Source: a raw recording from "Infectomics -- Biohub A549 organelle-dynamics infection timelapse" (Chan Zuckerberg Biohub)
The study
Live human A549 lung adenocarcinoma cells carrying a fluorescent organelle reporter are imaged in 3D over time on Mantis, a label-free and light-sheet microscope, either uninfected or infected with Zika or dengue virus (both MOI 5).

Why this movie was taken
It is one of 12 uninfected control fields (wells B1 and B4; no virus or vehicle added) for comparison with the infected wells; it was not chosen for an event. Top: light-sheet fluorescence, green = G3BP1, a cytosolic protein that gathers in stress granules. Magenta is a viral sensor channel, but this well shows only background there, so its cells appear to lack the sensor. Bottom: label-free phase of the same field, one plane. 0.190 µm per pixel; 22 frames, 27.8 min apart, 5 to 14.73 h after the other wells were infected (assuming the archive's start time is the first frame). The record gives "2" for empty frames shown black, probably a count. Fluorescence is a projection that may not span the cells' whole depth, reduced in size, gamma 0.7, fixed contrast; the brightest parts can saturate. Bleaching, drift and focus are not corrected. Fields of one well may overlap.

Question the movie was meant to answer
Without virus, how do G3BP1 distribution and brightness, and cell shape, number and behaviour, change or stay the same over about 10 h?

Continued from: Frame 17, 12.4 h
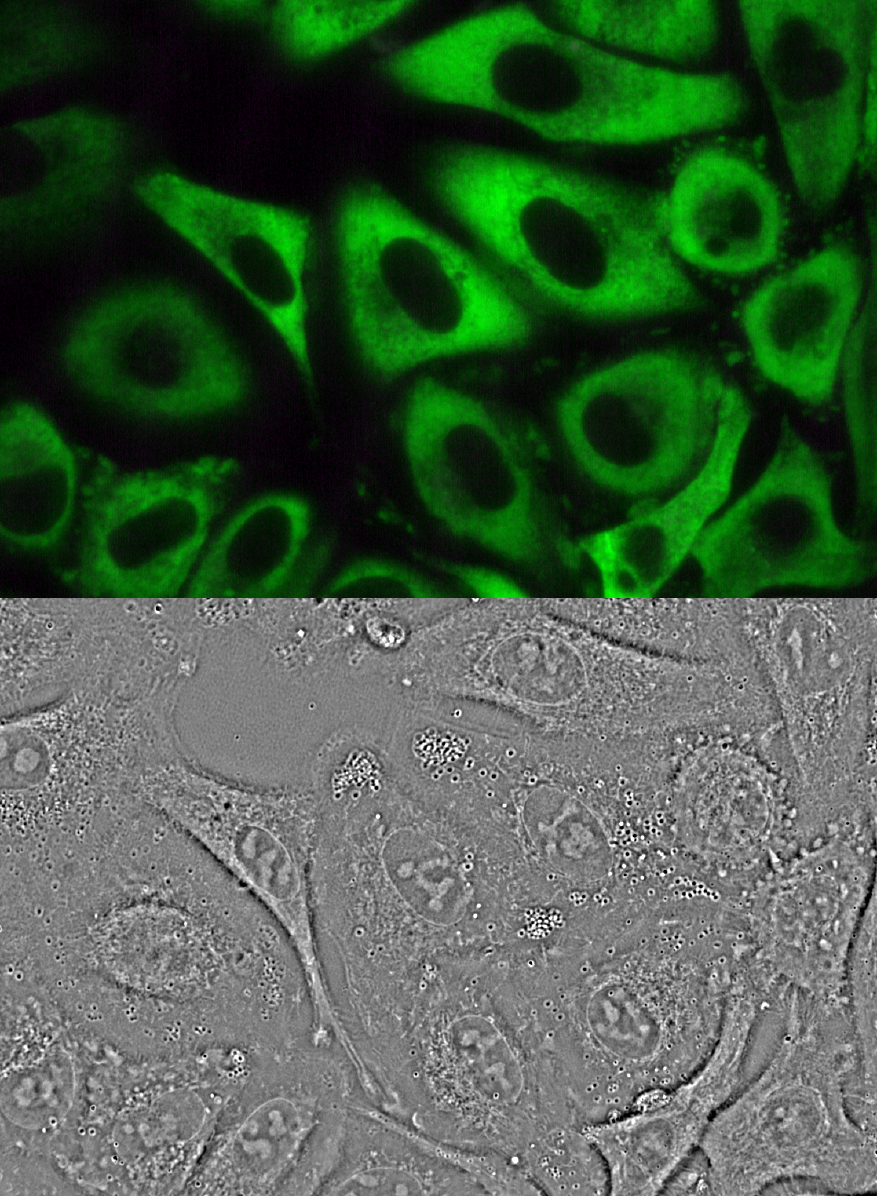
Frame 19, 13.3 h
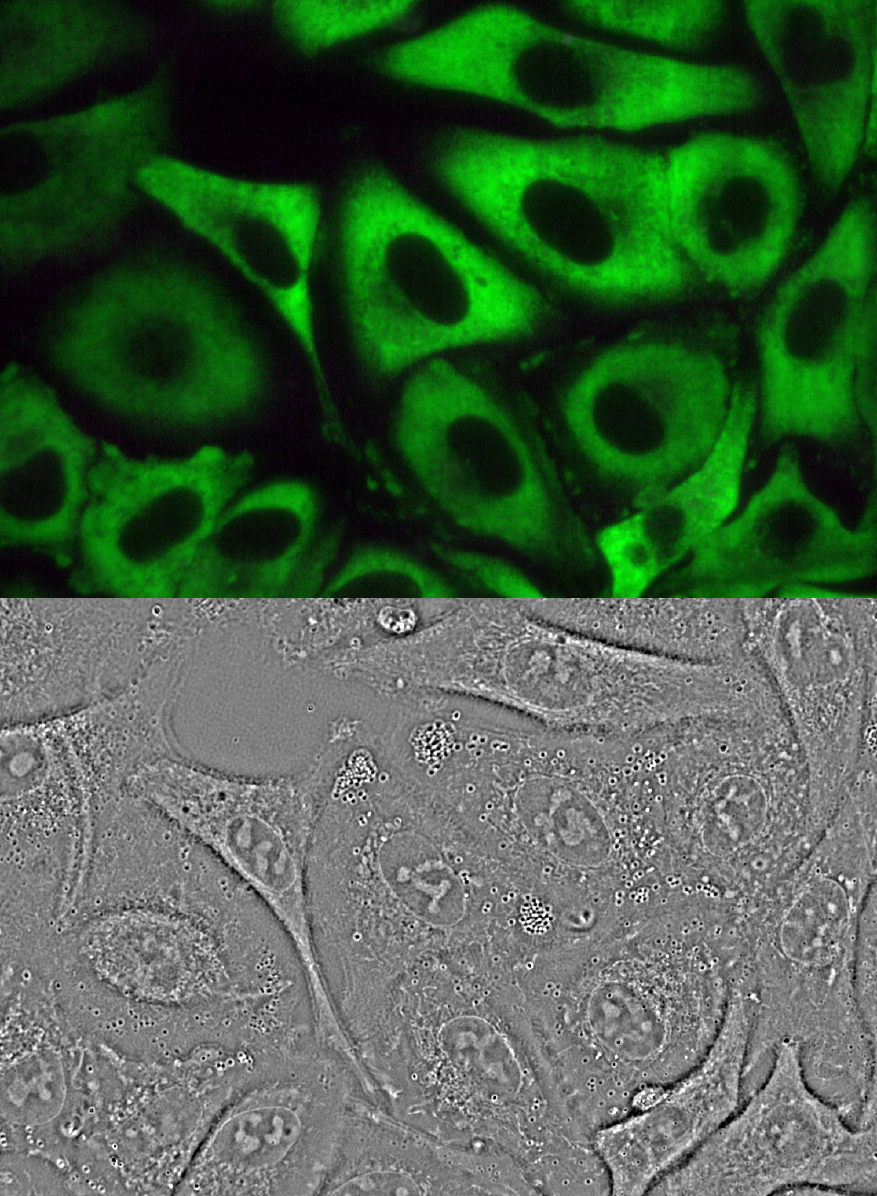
The new daughters are returning to interphase within about an hour of their first appearance as a pair. The brighter G3BP1-positive dots around them had roughly halved by 12.9 h as the cells respread, and fainter ones persist at 13.3 h; phase shows them as knobs on the margin, supporting blebs or retraction-fibre cytoplasm rather than stress granules. Nuclei again exclude G3BP1, and phase shows nucleoli in both, as expected when ribosomal RNA transcription resumes. The lower daughter lengthens around a smooth oval nucleus. The upper one keeps its small G3BP1-free spot, now abutting the main nucleus; this makes a nuclear lobe or micronucleus somewhat likelier, but a vacuole is not excluded.

The upper daughter has also spread against the adjacent presumed sister: a thin dark seam at 12.9 h had become less distinct by 13.3 h. This is probably close apposition or slight overlap, not fusion.

The triangular cell beside the small bright cell has gained stronger, concave phase edges, probably as cortical tension draws its margin inward between adhesions. The narrow cell's tail remains anchored. G3BP1 stays diffuse.

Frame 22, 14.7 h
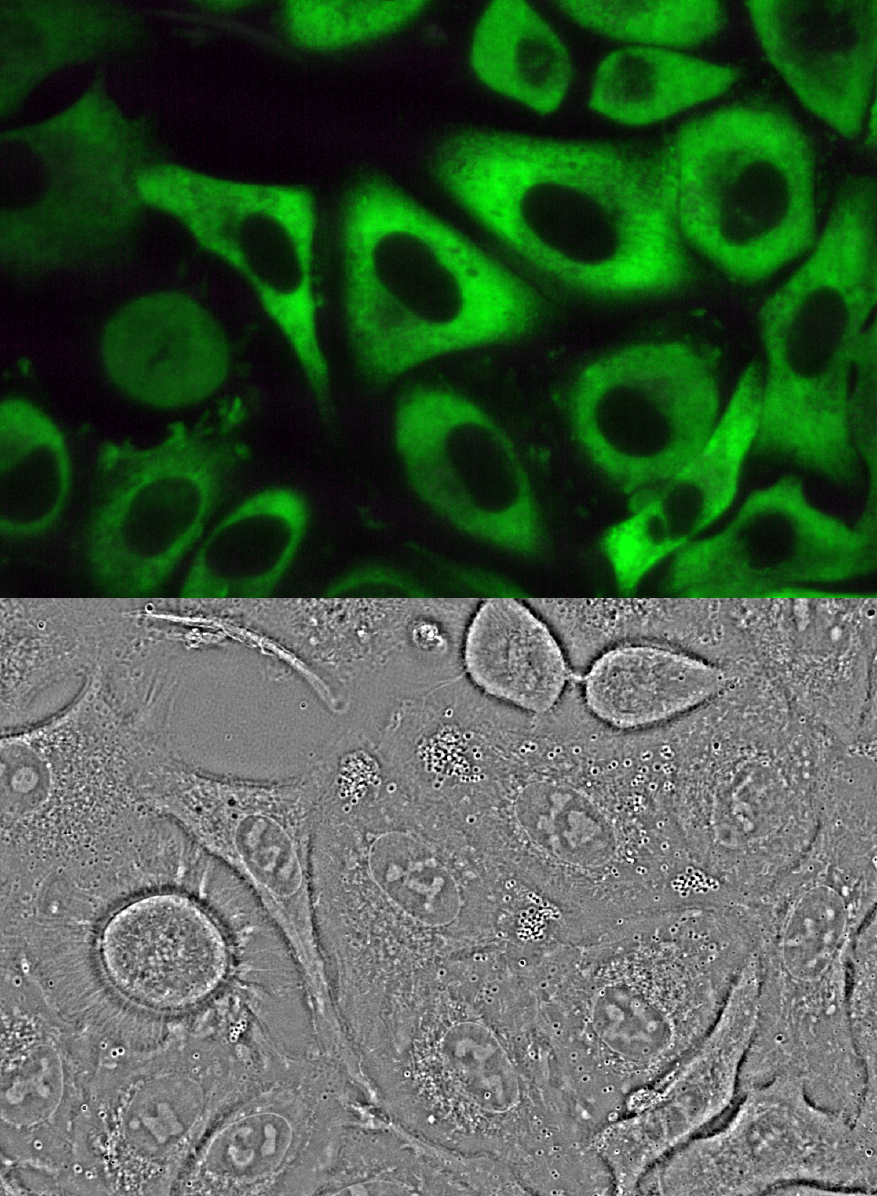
Two more cells are in mitosis, so this uninfected culture is still proliferating at the end of the movie. The elongated cell above the presumed sisters narrowed by 13.8 h and lost clear nucleoli in phase. It rounded by 14.3 h with G3BP1 filling the former nuclear space, and is now two daughters joined by a thin intercellular bridge, so abscission is incomplete. Each has a small G3BP1-poor zone, probably re-forming nucleus.

The dim broad cell beside the narrow one was still spread at 14.3 h but is now round, ringed by retraction fibres. G3BP1 fills it except for a small central slit, possibly condensed chromosomes.

The earlier upper daughter's G3BP1-free spot now seems part of the nuclear outline, divided by a thin strip, favouring a lobed nucleus. Its seam with the presumed sister has reappeared, supporting separate cells.

The narrow cell's tail regained G3BP1 signal at 13.8 h, was brightest at 14.3 h and faded again by 14.7 h while phase kept it in place. Reversal within half an hour is more readily explained by imaging depth than by cytoplasm flowing in and out. Even with repeated divisions, G3BP1 forms no visible stress granules.

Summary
These uninfected A549 cells kept G3BP1 dispersed in the cytoplasm, outside interphase nuclei, while they migrated, changed shape and divided. In other work, mRNA released from polysomes triggers granules and G3BP1 promotes them (PMC10824102); the absence of granule clusters here suggests no strong stress response, though it does not measure translation.

The narrow cell stretched into open substrate, pulled back sharply by 7.8 h, re-extended mostly between 8.7 and 9.2 h and had broadened into an anchored triangle by 10.1 h. A small bright cell, probably a settled rounded cell, had joined the layer by 5.9 h.

Three divisions completed chromosome separation: the dim cell rounded by 6.4–6.9 h and was two cells at 7.3 h; the right-hand cell rounded at 11.0 h and was two at 11.9 h; the upper cell rounded at 14.3 h and was a bridged pair at 14.7 h. G3BP1 filled each rounded cell, as expected once the nuclear envelope opens, and was excluded as nuclei re-formed. A fourth cell was rounded for probable mitosis at 14.7 h.

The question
The movie answers this partly. G3BP1 distribution is clear at this resolution: diffuse and without granule clusters from 5.0 to 14.7 h, apart from entry into the nuclear space during mitosis (6.4–6.9, 11.0–11.5, 14.3–14.7 h). The one exception is a tiny single focus beside one nucleus near the lower edge (7.3–10.1 h); another uninfected field of this well shows a similar dot, so it is unlikely to mean a stress response. Peripheral dots around dividing cells thinned on respreading (12.4–13.3 h) and match blebs in phase, so they are unlikely to be granules. Cell number rose through division, with no clear death, but cells crossing the field edge prevent a net growth rate. Shape and movement changed continually. Brightness is not settled: mean cell signal fell about 15% over the movie, and similarly in another field of the same well, but bleaching, imaging depth, rounding and thickness could cause this, and the recorded background dropped abruptly after 10.6 h in both fields. Severalfold differences between cells persist. One field cannot represent all controls, and small or brief granules could be missed.

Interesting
1. Neighbouring cells divided with different cortical behaviour. The first divider blebbed coarsely (6.9–7.3 h), and one daughter kept blebs beyond 9.6 h; later dividers rounded smoothly (11.0, 14.3 h), and the second pair showed only small marginal blebs afterwards (12.4–13.3 h). This could reflect cortical tension or membrane attachment. The difference is one of degree and the stages are not exactly matched; the cause is a guess. Test: image myosin II and phosphorylated ezrin through many mitoses.

2. Some cells carry an extra G3BP1-free compartment. The upper right-hand daughter's spot (12.4 h) later looked like a nuclear lobe; the small bright cell has a second space beside its nucleus from 8.2 h to the end. Lobes, micronuclei or vacuoles are possible. Confidence is moderate for the first being nuclear, low for the second. Test: DNA and lamin imaging.

3. The presumed sisters' refractile droplets behaved differently at opposite cell ends. Those facing open substrate, and the lower sister's own group, gathered into compact clusters by about 10 h that stayed compact; the upper sister's group facing the right-hand cell was compact until 11.0 h, then scattered as that neighbour rounded and divided (11.5–13.3 h). This could mean transport or tethering that changes as the cell margin spreads. The scattering is clear, its link to the neighbour and the droplets' identity are guesses. Test: BODIPY and ABCA3 labelling, with microtubule disruption.

